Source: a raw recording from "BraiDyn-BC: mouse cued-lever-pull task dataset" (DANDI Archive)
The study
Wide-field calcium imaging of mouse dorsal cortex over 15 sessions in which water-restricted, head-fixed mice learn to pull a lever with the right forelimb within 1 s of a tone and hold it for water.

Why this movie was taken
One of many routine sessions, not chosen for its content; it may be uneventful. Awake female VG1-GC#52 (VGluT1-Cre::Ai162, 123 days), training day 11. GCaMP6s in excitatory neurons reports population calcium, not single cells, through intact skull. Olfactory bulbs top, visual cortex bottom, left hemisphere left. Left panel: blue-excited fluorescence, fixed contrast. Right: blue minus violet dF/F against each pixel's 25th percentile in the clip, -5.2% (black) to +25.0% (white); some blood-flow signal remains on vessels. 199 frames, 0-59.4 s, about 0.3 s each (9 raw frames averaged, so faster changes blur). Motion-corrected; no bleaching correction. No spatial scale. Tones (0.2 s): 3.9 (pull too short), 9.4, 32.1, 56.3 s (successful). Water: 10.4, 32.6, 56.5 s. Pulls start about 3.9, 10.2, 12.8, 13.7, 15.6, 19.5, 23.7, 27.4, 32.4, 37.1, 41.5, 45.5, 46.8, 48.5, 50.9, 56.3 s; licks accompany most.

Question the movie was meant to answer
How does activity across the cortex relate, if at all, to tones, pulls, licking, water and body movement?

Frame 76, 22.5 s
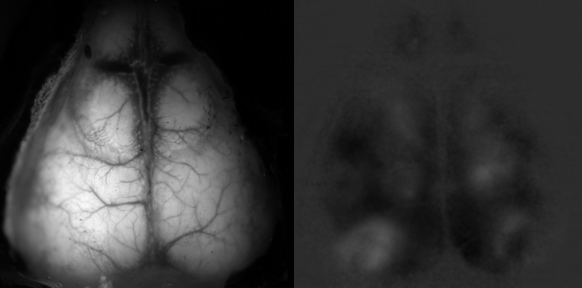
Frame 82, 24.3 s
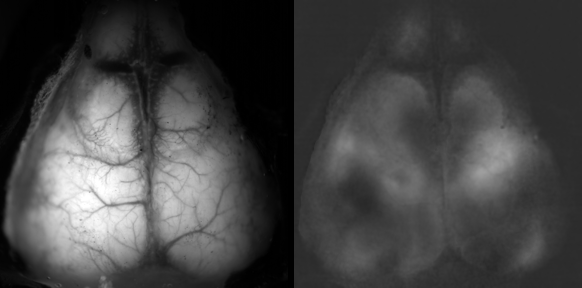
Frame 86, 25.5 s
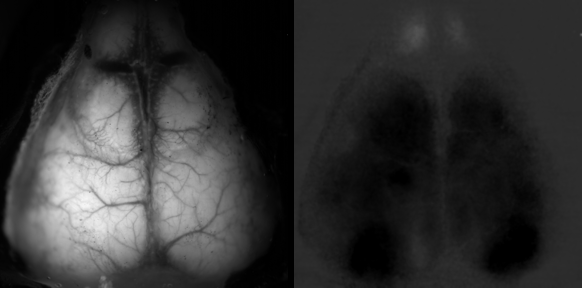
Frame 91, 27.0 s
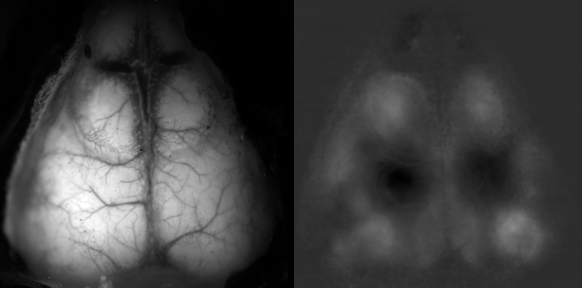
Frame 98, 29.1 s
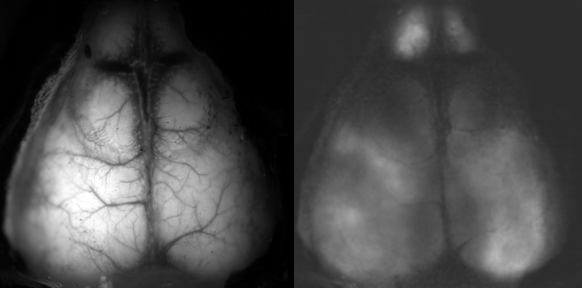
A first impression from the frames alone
Visual cortex sometimes activates as a ring or crescent around a low core. Seen: at 20.1 s right visual cortex forms a closed ring with a dimmer centre; at 55.8-56.1 s a crescent borders a dark core; at 50.7 s the posterior and lateral rim and a medial strip are raised around darker visual tissue. At 31.5 s the visual response is instead intense and broad. The notes mention visual activity starting at the lateral edge but not the rings. Established: primary visual cortex is bordered by higher visual areas and retinotopically organised. Inference: higher visual areas, or one part of the visual-field map, may be driven by movement or arousal while the primary core is quiet. A focal blood-flow dip in the centre is an alternative.

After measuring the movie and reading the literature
Visual-cortex ring mostly left over from a dip
In one mouse working in the dark, visual cortex briefly looked like a bright ring around a dim centre, but the centre brightened almost as much as the edge, so the ring mostly shows that the centre began lower.

The decisive tests of the reader's idea, an area map, eye position and full-rate timing, could not be run here. What follows concerns shape and timing only.

At 20.1 s, just after a lever pull, right visual cortex formed a bright ring. It is real: 8 of 8 rim sectors exceed the core, in both pixel halves, and blue alone shows it. The crescents at 55.8 and 50.7 s are also real but one-sided.

The tempting reading is that the rim woke while the core stayed quiet. For this one ring it did not. Between frames 66 and 68 core and rim each gained about 12%, and their gap stayed near 1.8%. Measured from the deepest frame in unclipped blue, the rim gained 14.7% and the core 14.0%. So most of the ring was a pre-existing dip at the centre, and perhaps a third formed at onset. That third goes against a pure leftover account and could be a fast outside-in spread blurred by 0.3 s averaging.

Nor is the leftover account general. Of nine ring-scoring events in three movies of this mouse, two fit it, four appear during a decline in which the core falls faster, and three are mixed. Rises usually favour the core: 35 of 59, with 15 equal and 9 favouring the rim. Re-timing the region's own spatial modes makes as strong a ring in 43% of runs, so no special ring mechanism is required.

Blood flow does not explain the 20.1 s ring: the rebuilt violet signal contributes little there and is uncorrelated with the core-rim gap. It may add a third of the contrast at 50.7 s. A similar somatosensory ring fails in blue, and I no longer count it.

The crescents keep some interest. At 55.5-56.1 s the core hardly changed (0.7%) while its medial-anterior side rose by up to 5.8%. In other events the active side was lateral or posterior, which a fixed belt of higher areas does not readily predict. I infer that parts of visual cortex fluctuate separately; what drives them is untested.

Averaging nine frames, per-pixel baselines and display clipping shape how these look, but five baselines and unclipped blue keep the 20.1 s ring. The clip is one minute from one session; patterns of this type occur by eye in 3 of 5 other movies.

The task ran in darkness, and the passages read of the source do not describe rings. PMC6510533 already shows ongoing activity adding to responses. What is left as new is a striking shape, not a mechanism.

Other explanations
1. Higher visual areas driven while the primary core is quiet: against for the ring, core gains 14.0 v rim 14.7%; for the crescents, side varies: medial in main 185-188, lateral in 16130931 at 78-80, posterior in main 168-170 and 16130920 at 101-103. No area map, so not excluded for the crescents. About 10% for ring, 25% for crescents.
2. Rapid outside-in spread: between frames 65 and 66 blue rim gained about 2.3% and core 1.7% (by subtraction). The 9-frame average would blur this; full-rate test not possible. About 10%.
3. Blood flow or subtraction: violet was rebuilt as blue minus right panel. Centred gap at frame 68: blue 1.91, right 1.64, violet 0.25%; right and violet gaps r 0.00, while the rebuilt violet core falls 1.2 s after activity, r -0.72, a positive control. It may supply a third of the contrast at frame 170 and may make the somatosensory ring. About 8% for the 20.1 s ring.
4. Visual drive of part of the visual-field map: task in darkness with near-infrared lights; leaked light and eye movements untested. About 7%.

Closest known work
Nearest: PMC6510533 (opened, passages): wide-field voltage and calcium imaging; large ongoing fluctuations add to visual responses and monocular V1 is less bilateral. Same: a fluctuation adding to a local level; unequal visual cortices. Differs: visual task. Left as new: only the ring/crescent shapes in darkness, a descriptive case.
PMC5883328 (opened, passages): arousal depolarises then hyperpolarises V1, only hyperpolarises LM; voltage, running, area averages.
PMC5218535 (opened, passages): almost continuous ring of visual areas around V1; visually mapped, no spontaneous ring.
PMC5550430 (opened, passages): drug-induced V1 events as standing waves; epileptiform.
PMC11002944, PMC7366664: abstracts only.

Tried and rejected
Could not be run: retinotopic or area overlay, eye position and pupil, full-rate traces, violet movie itself. Came out against me: blue trough-to-ring gain, blue test of the somatosensory ring, rim-favouring rises in 9 of 59, including 16130920 frames 76-79 with core 5.7 v rim 6.8%. Ring-shaped increments also exist: 2-frame scores above 0.5 in 6 main-movie frames including 67, and 3 frames of 16130920, maximum 0.97.
Rejected: repeated frames and white saturation; floor clipping as the source (blue is free of it); baseline choice; violet as sole cause. Seed maps showed visual-wide modules, not a rim module. Site check: core-rim difference here is at the 95th percentile of 91 cortical sites in absolute size but 79th relative to core SD.

